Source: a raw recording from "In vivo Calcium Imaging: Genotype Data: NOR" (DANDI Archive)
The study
Male mice of an HIV-1 Tat transgenic line, a model of how this viral protein affects the brain, carry a head-mounted one-photon nVista miniscope. Neuronal calcium activity is compared between Tat(+) mice and Tat(-) controls, without drug treatment.

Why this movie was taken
It is one of many recordings for that genotype comparison, not chosen for what it shows. This is a Tat(-) control (Animal#5, male, 104 days old), about 4 min into a novel object recognition (NOR) session. Left: fluorescence at fixed contrast. Right: same field as dF/F with diffuse background removed, from each pixel's 35th percentile in this clip (black) to +2.4% (white); a neuron appears as a bright spot when its calcium rises, but vessel and lens edges can flicker with movement. The clip covers 0 to 59.64 s in 200 frames, about 0.3 s apart, each averaging 3 raw frames (about 10 Hz); pixels were binned 3x3 and rigid motion corrected. Bleaching was not corrected. Brain region, indicator, scale and object-contact times are not given, so activity cannot be tied to behaviour. The picture may be rotated or mirrored.

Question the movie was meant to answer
Does calcium activity occur in this control mouse's field during this minute of the session, and if so, where, when and how often?

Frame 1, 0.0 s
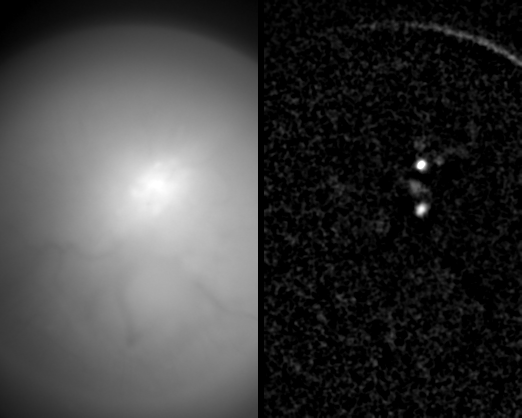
The tissue under this lens is a population of neurons carrying a fluorescent calcium indicator, crossed by blood vessels that show as dark branching lines because haemoglobin absorbs the light. When such a neuron fires, voltage-gated channels let calcium in and the indicator brightens within a fraction of a second. Pumps and exchangers then clear the calcium, and the signal fades over roughly a second or more, depending on the indicator, so each flash usually stands for a burst of spikes rather than a single one. The recording asks how often, and in which cells, this happens in a Tat(-) control mouse exploring objects, as the baseline against which the effect of Tat is judged.

Two neurons already have raised calcium as the clip opens: compact, soma-like spots at opposite margins of the brightest tissue, one saturating the scale and the other nearly so. Their onsets came earlier, so they may be at peak or already decaying. A weaker, broader glow between them is probably out-of-focus cells or neuropil, and faint patches beside the stronger cell could be weakly active neighbours. The rest of the field shows only noise, so activity is sparse and local; the curved bright rim is the lens edge. That the brightest tissue holds the active cells probably reflects denser labelling or better focus there.

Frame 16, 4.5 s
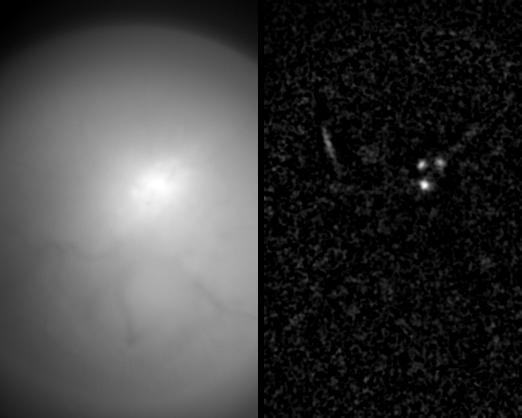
Firing passes between neighbouring neurons instead of rising across the field. The lower of the two initially active cells shows an almost pure decay: its calcium falls to a faint trace by about 2.4 s and is gone by 4.5 s, as expected when spiking stops and pumps clear the load. The upper cell stays bright until at least 3.6 s, longer than that decay, so it probably kept firing. The faint patch beside it proves to be a neuron that fires twice: its calcium peaks near 1.2 s, falls by almost half by about 2 s, then climbs to saturation at 3.3–3.6 s. That fits two bursts some 2.4 s apart, with partial clearance between them.

By 4.5 s both of these cells have dimmed and another neuron just below them has lit up, dark at 4.2 s and so recruited within about 0.3 s. The glow between the first two cells peaked near 1.5 s and faded. Brief vessel outlines and a shifting lens rim show brain movement in the first three seconds, but the rim is nearly still while the two cells dim, so falling calcium explains that better than focus. A thin bright streak now lies along a small vessel; with the rim still, a stretch of blood with fewer light-absorbing red cells is likelier than a displaced vessel edge.

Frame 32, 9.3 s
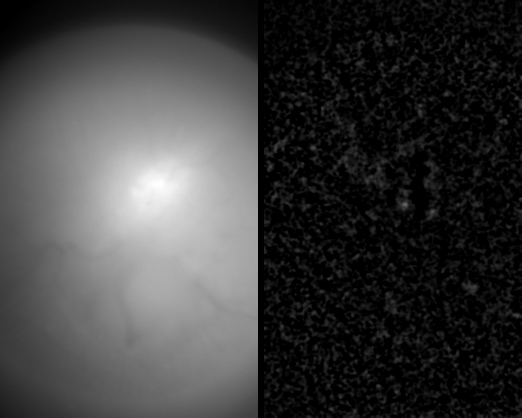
The three neighbouring neurons stop firing strongly and clear their calcium, leaving the field nearly quiet. The two upper cells drop to faint traces by 5.4 s. The cell just below them falls to about half by 5.7 s, recovers slightly at 6.0–6.3 s, then sinks to a weak glow at 6.9–7.8 s and is lost by 9.3 s. That small rebound suggests a few further spikes interrupting the decline, after which extrusion and buffering of calcium dominate.

A weaker spot appears beyond the trio at 6.0 s and holds its place through 9.3 s, so it is probably another neuron firing at a low rate or lying out of focus. A still fainter spot farther along, clearest at 7.8–8.4 s, is less certain.

The streak in the small vessel moves on along its line by 5.1 s with a dark stretch following behind it, while the lens rim stays still. That is what blood flow would do: a segment poor in red cells lets tissue fluorescence through, and denser blood behind it absorbs more. The dark gap across the trio's site at 9.3 s may be a matter of baseline or background subtraction, so it is not evidence of inhibition.

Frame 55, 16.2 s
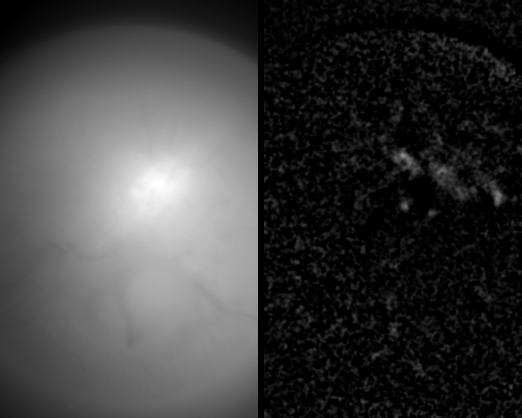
The population is mostly quiet until about 15 s, then fluorescence begins to rise over a broad area beside the brightest tissue. Before that, one compact spot beside the dark gap holds its position, strengthening at 10.5 s and again at about 14.1 s with a weaker phase between, which suggests a neuron firing intermittently. Across the gap, a broader patch appears by 11.4–11.7 s, dims within a second and lingers, and a compact spot at its far edge flashes at 14.4 s, so at least one neuron there fires a short burst within blurred cells or neuropil.

By 16.2 s elongated patches brighten together in a diagonal band, lying within a diffuse glow that has spread over the tissue on that side of the core since about 15.6 s. The rest of the field rises much less. Many cells or their neuropil gaining calcium together, perhaps through shared input, would give such a regional rise. The lens rim shifts slightly at the same time, but movement alone does not make a broad area brighter, so I favour activity; a local change in blood volume cannot be excluded.

Bright segments pass along the small vessel at 11.7–12.6 and 14.1–14.9 s with the rim still, again like stretches of blood poor in red cells. The gap still gives no evidence of inhibition.

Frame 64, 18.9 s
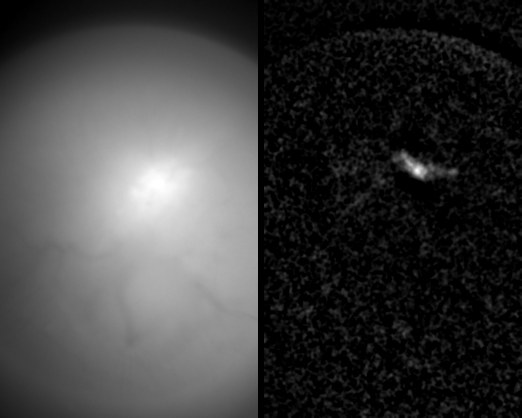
The regional rise peaks and recedes while individual neurons stand out within it. The broad glow beside the core reaches about 3.5% above baseline at 16.8 s and is mostly gone by 18.6 s, whereas the lens rim keeps its slight displacement, so movement does not explain it. Shared activation of cells and neuropil is the likeliest cause, with blood volume as an alternative.

The upper patch of the band persists and sharpens, and by 18.0 s a compact focus emerges at its lower end, nearly saturating by 18.9 s. This is probably a soma whose repeated spiking adds calcium faster than it is cleared, with neighbouring cells or neuropil making up the elongated remainder. A second neuron, farther along the band, flashes by 16.8 s at the spot that flashed at 14.4 s, dims by 17.4 s and leaves a weak, fluctuating trace, which fits a repeated short burst. The patch farthest along fades by 18.6 s, and the intermittent cell across the gap is lost by about 17.4 s.

Away from these cells, a bright streak advances along the small vessel between 17.1 and 18.0 s with a dark segment behind it, another stretch of plasma with few absorbing red cells followed by denser blood.

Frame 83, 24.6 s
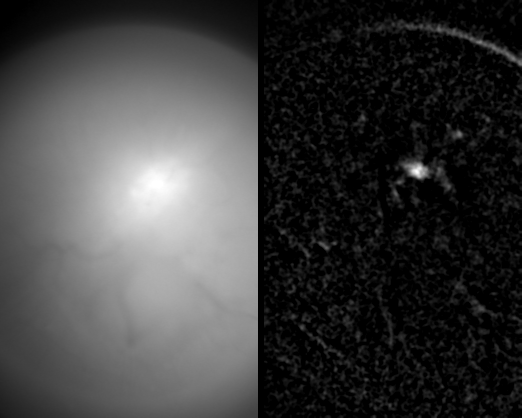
One neuron dominates the field with the longest strong calcium elevation so far. The soma at the lower end of the band climbs from 18.9 s and saturates the scale by about 20 s. The unsubtracted fluorescence is not clipped there and keeps rising slowly until about 23 s, so the apparent plateau is a long accumulation, probably continued spiking that outpaces extrusion. The elongated tissue above it fades and shortens from about 21.6 s while the soma stays bright, so the two are at least partly separate sources.

The weaker neuron farther along the band fires twice more, peaking at 20.1 and 22.5 s, about as often as before. Near it, another compact cell rises from 23.4 s, peaks at 24.0 s and is fading by 24.3 s, a brief burst while the lens rim is still. Two faint spots below the soma at 22.8 and 23.7 s hold their places and could be weakly active cells; one matches the earlier intermittent neuron.

The soma's fluorescence is already slipping by 24.0 s, so its drop at 24.6 s is at least partly a real fall in calcium. The rim and vessel outlines brighten only after that, and the new branching patches around the cell may be brain movement; I would not count them as firing.

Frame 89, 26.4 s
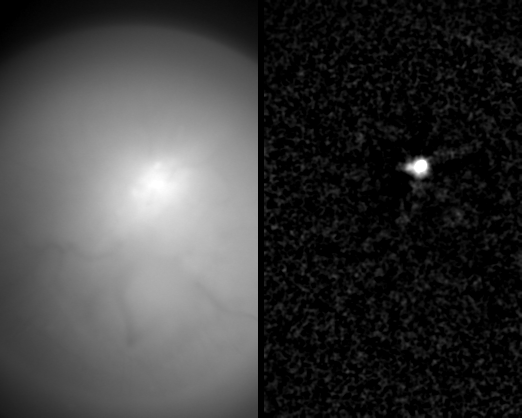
A second neuron, close beside the long-firing soma, takes over with a strong calcium rise. A compact focus emerges at the upper edge of the dimmed patch by 24.9–25.2 s, saturates the scale by 25.5 s and grows into a round, bright soma by 26.4 s. The new peak is offset from the old one by several times more than any displacement of the lens rim or vessels, so it is a neighbour and not the same cell moved. It occupies the position of the upper cell that was bright as the clip opened, so this is probably that neuron firing again. The rise is probably repeated spiking adding calcium faster than pumps remove it. It starts during brain movement, and a slight focus change may add to it.

A dimmer lobe stays attached on the side of the old soma, most likely that first cell still clearing its calcium. The branching patches fade along with the vessel outlines and rim by 26.1 s, supporting a movement origin. The separate spot above the soma at 24.6–25.2 s also fades during that movement, so its firing remains uncertain. Strong activity is otherwise confined to this one site.

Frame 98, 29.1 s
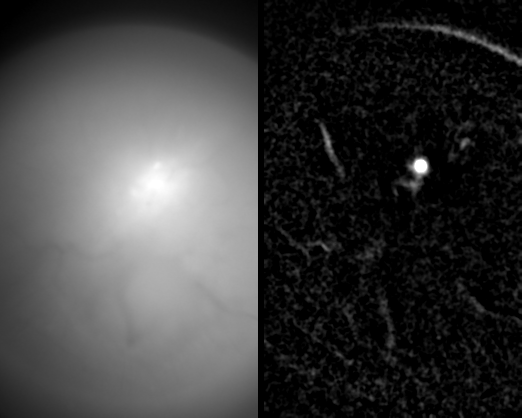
One neuron keeps gaining calcium for about two more seconds and then begins to turn over. The soma that lit up by 26.4 s is clipped and fixed in place through 29.1 s, but its unclipped raw signal grows by about a third, peaks near 28.5 s and is just lower by 29.1 s. A rise lasting more than three seconds in all needs continued spiking, since extrusion runs throughout. The lens rim brightens again at 28.8–29.1 s, with too little displacement to move the cell out of view.

The side lobe fades by 27.0 s while the soma stays bright, which fits the neighbouring soma that fired first clearing its calcium, and argues against a dendrite. A diffuse patch below the soma strengthens by 27.0 s, sharpens at 27.6 s and persists, probably weakly active cells or neuropil at the site that glowed early in the clip. Beyond the soma, a compact spot peaks at 27.9 s and nearly fades by 28.8 s, fitting a brief burst; its return at 29.1 s coincides with movement and is uncertain.

In the small vessel, one bright segment advances between 27.0 and 27.6 s while the rim stays faint, and another follows at 28.8–29.1 s, supporting passing plasma gaps. Other vessel outlines at 29.1 s are probably movement.

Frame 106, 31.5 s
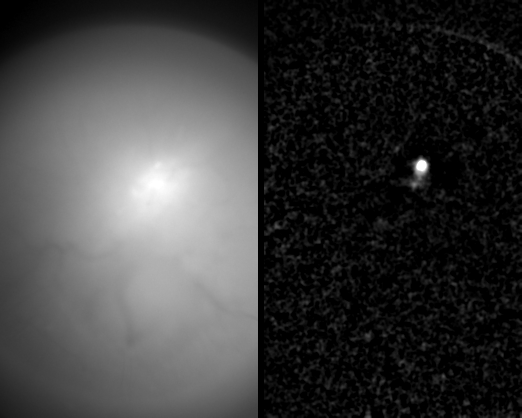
The dominant neuron is now clearing calcium, although it still saturates the scale. Its unclipped raw signal falls steadily from 29.1 s, apart from a small recovery near 30.9 s, and by 31.5 s stands about a third below its peak; the clipped core shrinks in step. The shrinkage starts while the lens rim is still bright and continues as it fades, so it follows calcium more than focus. A fall this gradual suggests that spiking is tapering off rather than stopping, with the small recovery perhaps a few extra spikes.

Directly below the soma, a dim lobe strengthens at 31.5 s and joins the persistent patch beneath. This could be an adjoining neuron beginning to fire, or a slight shift of the tissue, and one frame cannot decide. The spot beyond the soma fades by 30.0 s while the rim is still bright, so its return at 29.1 s remains uncertain.

In the small vessel, the bright segment advances again by 29.4 s and is replaced by a dark stretch at 30.0 s, despite the still-bright rim, which strengthens the plasma-gap reading. Elsewhere, vessel outlines fade and no new cells light up.

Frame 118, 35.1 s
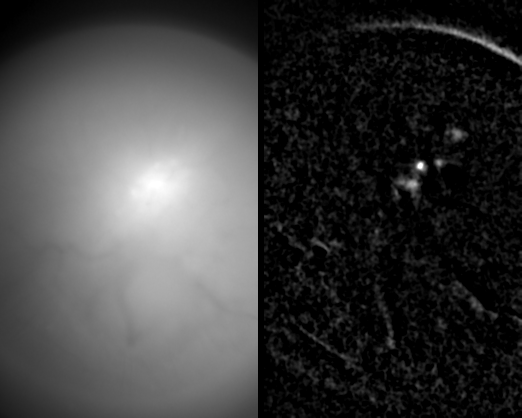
The long-firing neuron keeps losing calcium, while the tissue just below it gains some. The saturated core of the soma shrinks steadily from 31.5 to 34.5 s, and the unclipped raw signal falls to under a third of its peak. The lens rim stays faint through that time, so this is a real decline. It has taken about four seconds to fall by half, slower than the first lower cell's decay, so occasional spikes are probably still stretching it.

The patch below strengthens by 32.7–33.3 s, then eases slightly by 34.5 s. Because it rises as the soma falls, it is at least partly a separate source, probably a neighbouring neuron or neuropil with modest firing.

At 35.1 s the rim and vessel outlines brighten sharply, indicating brain movement. Two spots appear beyond the soma and the lower patch spreads in the same moment. The nearer spot sits exactly where a neuron saturated at 3.6 s, so a cell is certainly there, but with movement present I would not yet count either as firing. The soma remains bright but smaller.

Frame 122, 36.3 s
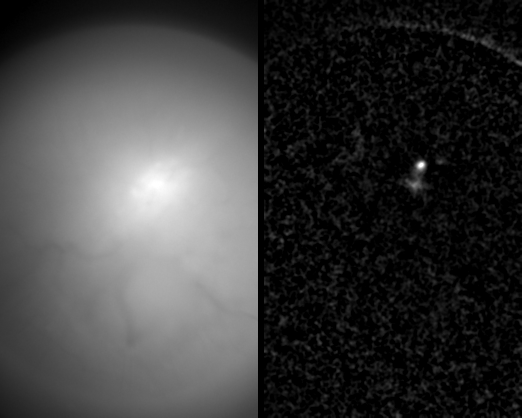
The long-firing neuron still holds raised calcium almost eleven seconds after it first saturated the scale, but the decline has only paused. Its clipped core grows slightly to 35.4 s and then shrinks again through 36.3 s, and the raw signal follows the same course. A few extra spikes would do this; the rebound coincides with brain movement, so a small focus change could also contribute.

The two spots beyond this soma fade together with the lens rim and vessel outlines. The farther one is lost by 36.0 s, which favours brain movement, though two brief calcium transients decaying over the same second would look alike. The nearer one leaves a faint trace at 36.3 s at the site of the neuron that saturated at 3.6 s, so it may be that cell weakly active, with movement making it look brighter.

The patch below the soma loses its side extension and dims but does not disappear. Movement probably exaggerated its spread, while the remaining core fits the modest activity of neighbouring cells or neuropil seen before 35.1 s. No new neuron lights up.

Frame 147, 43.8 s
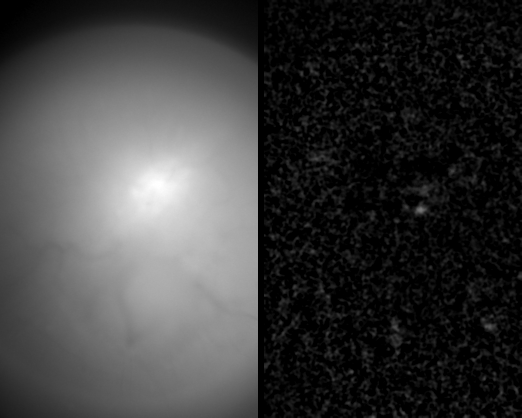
The neuron that dominated for over ten seconds finally clears its calcium, and activity passes to another cell. Its soma is still bright at 37.5 s, weak by 38.7 s and absent at 40.2 s, so spiking has probably become too sparse to offset extrusion. The patch below outlasts it, brightening again at 38.4 s before fading to a trace, which again favours a separate source. The intermittent neuron farther below flickers weakly at about the same time.

The neuron that flashed repeatedly between 14 and 23 s now fires again: dark at 38.7 s, it appears by 39.6 s and peaks at 39.9–40.2 s. It dims by 40.8–41.4 s, peaks again at 42.6 s and is nearly gone by 43.8 s, which fits a strong burst followed by a weaker one. At 43.8 s a compact spot appears below the old soma, at the place of the lower cell that was active as the clip opened, so it is probably the same neuron firing once more. The dark area at the old soma's site may reflect baseline or background subtraction, so it does not show inhibition.

A bright stretch crosses the small vessel from about 37.0 to 37.8 s, and a second, slower one runs down another vessel from 38.4 to 40 s, supporting passing plasma gaps. Other brief patches remain uncertain.

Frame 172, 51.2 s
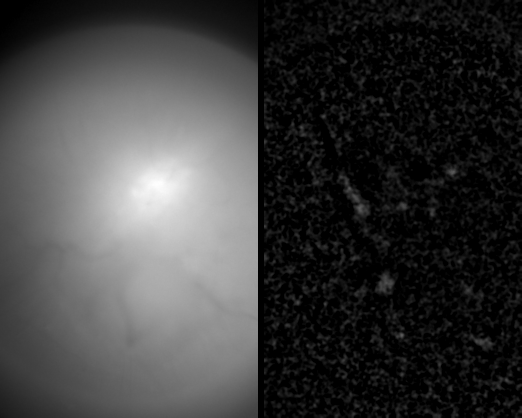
Firing now passes among several neurons around the dark area at the old soma's site, with none dominating. The cell that appeared at 43.8 s is gone by 45.0 s, fitting a short burst. Just above it, an already faint patch brightens by 45.0 s, peaks near 45.9 s, then fades gradually through 47.4 s. Its blurred outline suggests a soma with active neighbours or neuropil.

Across the dark area, the repeatedly firing neuron last strong at 40.2 s is weak at 45.0–46.2 s, peaks sharply at 48.3 s, falls by about half by 49.2 s, peaks again at 50.3 s and is nearly spent by 51.2 s. This fits two bursts about two seconds apart, with calcium extruded between them. Two more compact spots light up by 50.0 s and have largely faded by 51.2 s, probably separate neurons firing briefly; one is the intermittent cell seen since 6 s. Their near-coincidence might reflect shared input, but one event cannot show it.

At 51.2 s a bright segment with a dark stretch behind it occupies the small vessel, again resembling a plasma gap. The broad patch farther down lies on a second vessel's line and shifts slightly from 50.0 s, so flow or a blurred cell could explain it.

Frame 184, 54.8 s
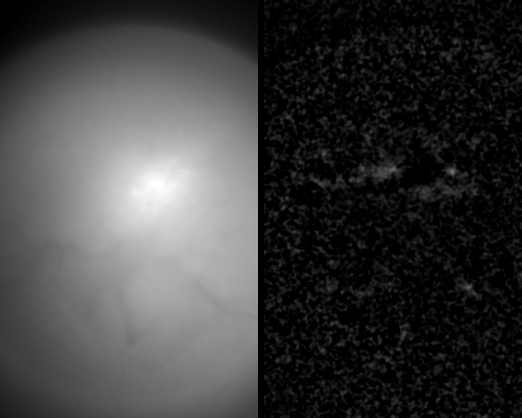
One neuron now fires intermittently while its neighbours stay nearly quiet. The compact cell across the dark area, the one that peaked at 48.3 and 50.3 s, rises again to a peak at 52.1 s, fades almost to background by 53.0 s, peaks once more at 53.6 s and then dims to a weaker signal that persists through 54.8 s. This fits short bursts about one and a half to two seconds apart, with calcium extruded between them and perhaps a few trailing spikes. A faint spot nearer the old soma, the earlier intermittent cell, holds through 52.4 s and is lost by 53.0 s.

Between 52.7 and 53.6 s the diffuse fluorescence of the whole field steps up by about 2% and falls back within a second or so. It does not come from any one cell: many out-of-focus processes gaining calcium together, or a change in blood volume, could cause it.

The broad patch farther down was probably flow rather than a blurred cell: it travels along a vessel between 51.2 and 53.0 s, as a passing plasma gap would.

At 54.8 s elongated patches flank the dark area. The lower one was already faint at 54.2 s, so it could be weakly active cells or neuropil; the other appears abruptly with a thin extension, so movement or flow remains possible. The dark area fades and returns here, still without showing inhibition.

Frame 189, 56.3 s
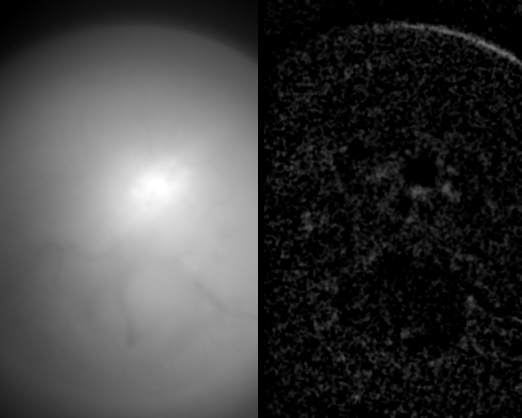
Several neurons around the dark area fire modestly, close together in time, while diffuse fluorescence rises across the tissue. From 54.5 s the whole field brightens, by about 2% at the margins and over 3% to one side of the brightest tissue by 56.3 s, while a round pale region lower in the field lags. Such uneven, widespread brightening fits neuropil and out-of-focus cells becoming active together; a change in blood volume could add to it.

The patch across the dark area from the intermittent cell sharpens to a compact focus by 55.4 s and fades over the next second. That time course, with the lens rim still faint, makes a firing neuron with active neuropil more likely than the movement or flow I allowed for at 54.8 s.

The lower patch resolves into at least two probable cells. The one just below the intermittent cell peaks at 55.4 s, at the place where a neuron flashed at 24.0 s. Its neighbour strengthens by 55.7–56.0 s as the first declines, so their spiking is at least partly separate. The intermittent cell itself fades to a trace. Shared input could explain the clustering.

The thin extension fades by about 55.7 s and could be a vessel or a process. At 56.3 s the rim brightens sharply, so movement may exaggerate the final dimming.

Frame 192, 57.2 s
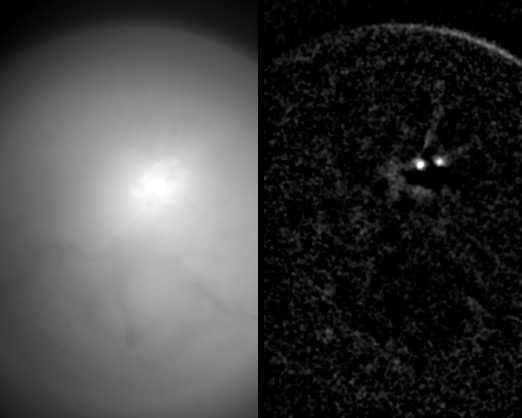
Two neighbouring neurons at the edge of the dark area fire strongly, one shortly after the other. The first appears as a compact soma by 56.6 s, is much brighter at 56.9 s and is still climbing slightly at 57.2 s. The second emerges at 56.9 s and nearly saturates the scale at 57.2 s. They occupy the sites of the two upper neurons that were bright together at 3.6 s, so this pair has probably fired in company before. Such fast rises fit bursts of spikes letting in calcium. The lens rim was already bright at 56.3 s, when both sites were dark, and it stays bright, so movement alone is unlikely to explain the staggered onsets. The lag could reflect a connection or shared input reaching the cells at different times, but so few sequences cannot distinguish these from chance.

The diffuse rise across the tissue holds at roughly 2–3%. Among the cells fading earlier, one is lost by 56.6 s and the other leaves only a weak patch. A thin line leading toward the second soma at 57.2 s could be a dendrite, but a vessel edge or plasma gap is equally possible. The dark area widens beside the two bright somata, which favours background subtraction over inhibition.

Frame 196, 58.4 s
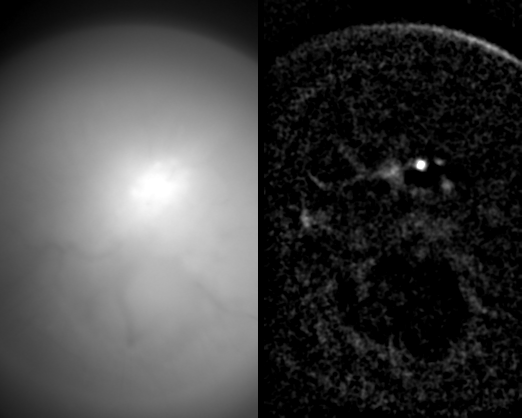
The two neighbouring neurons now part ways, and from about 57.8 s the tissue around them brightens as a whole. The second to fire stays saturated and its clipped core broadens by 57.5 s, so it probably continues spiking. The first peaks at 57.5 s, then dims steadily to a weak trace by 58.4 s, as expected when spiking stops and extrusion dominates. Because one soma fades while its neighbour holds, a shared focus change cannot easily explain the drop.

Diffuse fluorescence climbs steeply, from about 2% to nearly 5% above baseline averaged over the field between 57.8 and 58.4 s. It climbs most in the brightest tissue and beside it, and least over a round pale region lower down, which then looks dark once the background is removed. Rising calcium in neuropil and many blurred cells is a likely cause. Less blood absorbing the light could do the same: in mouse cortex, a calcium-insensitive protein also brightens by about 1% when the animal starts to run (PMC12119086).

The thin line leading to the saturated soma is almost gone by 58.1 s, which favours a vessel edge or plasma gap over a dendrite. Beside this pair, a patch strengthens through 58.4 s where a focus fired at 55.4 s, and a spot across the dark area reappears at 58.4 s at the site active at 24.0 and 55.4 s. The rim remains bright, so movement could contribute to the vessel-like streaks.

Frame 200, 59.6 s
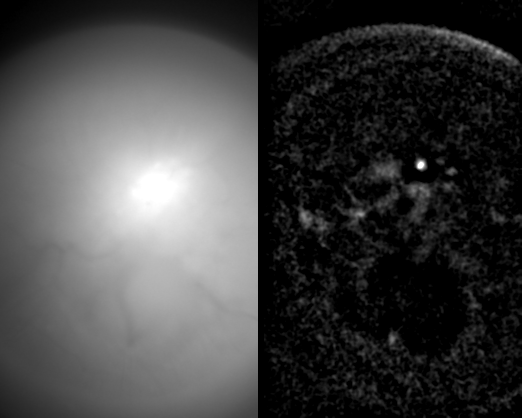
One neuron keeps its calcium high as the clip ends, two nearby cells fire briefly, and the whole tissue brightens more than at any earlier time. Diffuse fluorescence averages about 6% above baseline by 59.6 s and 8% in the brightest tissue, against about 3% over the round pale region below. This unevenness argues against a simple change in illumination. Many neurons and their neuropil becoming active together would explain it, but a fall in blood volume is not excluded, and the rise had not ended when the clip did.

The saturated soma holds through 59.6 s with a smaller clipped core, so spiking may be slowing, although the rising background also lowers its contrast. The spot across the dark area peaks at 58.7 s and fades over the next second. A second focus, at the place of the lower cell active at 0 and 43.8 s, emerges at 58.7 s, peaks at 59.0 s and then dims into a diffuse patch. These compact rises fit short bursts. The rim is still bright, so the branching outlines and patches farther away may include movement. In a vessel away from these cells, a bright spot advances steadily from 58.7 to 59.6 s, again resembling a plasma gap.

Across this minute, calcium activity does occur: mostly sparse, concentrated in the brightest tissue and passing among a few recurrently firing neurons, with one elevation lasting over ten seconds, a regional rise near 17 s and a field-wide rise at the end.

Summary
Neurons under the lens signal through calcium: spikes open voltage-gated channels, calcium enters and brightens the indicator, then pumps and buffers clear it over seconds. For most of the minute firing was sparse and passed among a few neurons in the brightest tissue. Two somata were active at the start; one decayed by 4.5 s while a neighbour of the other fired at 1.2 and 3.3–3.6 s. The field was nearly quiet from about 9 to 15 s. A broad glow then rose beside the brightest tissue, peaking at about 3.5% near 17 s, and one soma accumulated calcium until about 23 s. A separate neuron beside it rose from 25 s, peaked at 28.5 s and took until about 40 s to clear. Briefer bursts followed in surrounding cells from 40 to 56 s. Two neighbours fired in succession at 56.6–57.2 s. From 54.5 s, and steeply from 57.8 s, fluorescence rose across the whole field, reaching 8% in the brightest tissue.

Several sites recur. The soma of 0, 25–40 and 57–60 s is one position, its neighbour fired at 1.2, 3.6 and 57 s, and the 18.9 s soma is offset by far more than the tissue moved, so it is another cell.

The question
Calcium activity does occur, and the movie answers that clearly. It answers where and when fairly well: compact somata in the brightest tissue, throughout except for the quiet around 9–14 s. How often is answered partly. I count about 25 separable transients from eight sites, plus weaker ones. A single small neuron gives ten of them (14.4, 16.8, 20.1, 22.5, 39.9, 42.6, 48.3, 50.3, 52.1 and 53.6 s). Clipping merges bursts and blurred patches may hold several cells. Brain movement, marked by the lens rim near 0–3, 25, 29, 35 s and after 56.3 s, makes weak events uncertain. One control animal and one minute cannot show a Tat effect or link firing to objects.

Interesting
1. A few neurons supply most events, often in short bursts about 1.5–3 s apart. Activity may be concentrated in very active cells, or labelling and focus may favour them. The strongest soma began two of its episodes within about a second of brain movement, so movement-related firing or a slight focus change may matter. I am fairly sure of the recurrence, not of the cause. Cell extraction over the whole session, aligned to behaviour video, would test it.

2. The final field-wide rise is larger than anything earlier, and three other control clips from this dataset stay within about 2.2% of their own baselines. It is uneven, so not simply brighter illumination. Population and neuropil activity is a likely cause: in striatal cholinergic cells imaged by microendoscope, such neuropil signal was traced to collective spiking (PMC6338468). Blood volume can also change apparent fluorescence without calcium (PMC12119086). I am sure of the rise and unsure of its origin. A calcium-independent reference channel and the following minutes would decide.

3. Nine bright segments, each trailed by a dark stretch, ran the same way along one small vessel (about 4.5, 11.7, 14.1, 17.1, 21.9, 27.0, 28.9, 37.0 and 50.7 s), each crossing the visible stretch in well under 1.5 s; a second vessel carried slower ones. They are probably plasma gaps between red cells, perhaps opened by passing leukocytes with red cells crowded behind. Irregular flow is worth comparing with Tat(+) mice, because Tat expression disrupts the blood–brain barrier and increases leukocyte entry in another Tat mouse study (PMC9187557). I am sure of the travel, less of the cause. Full-rate imaging with a plasma dye would test it.

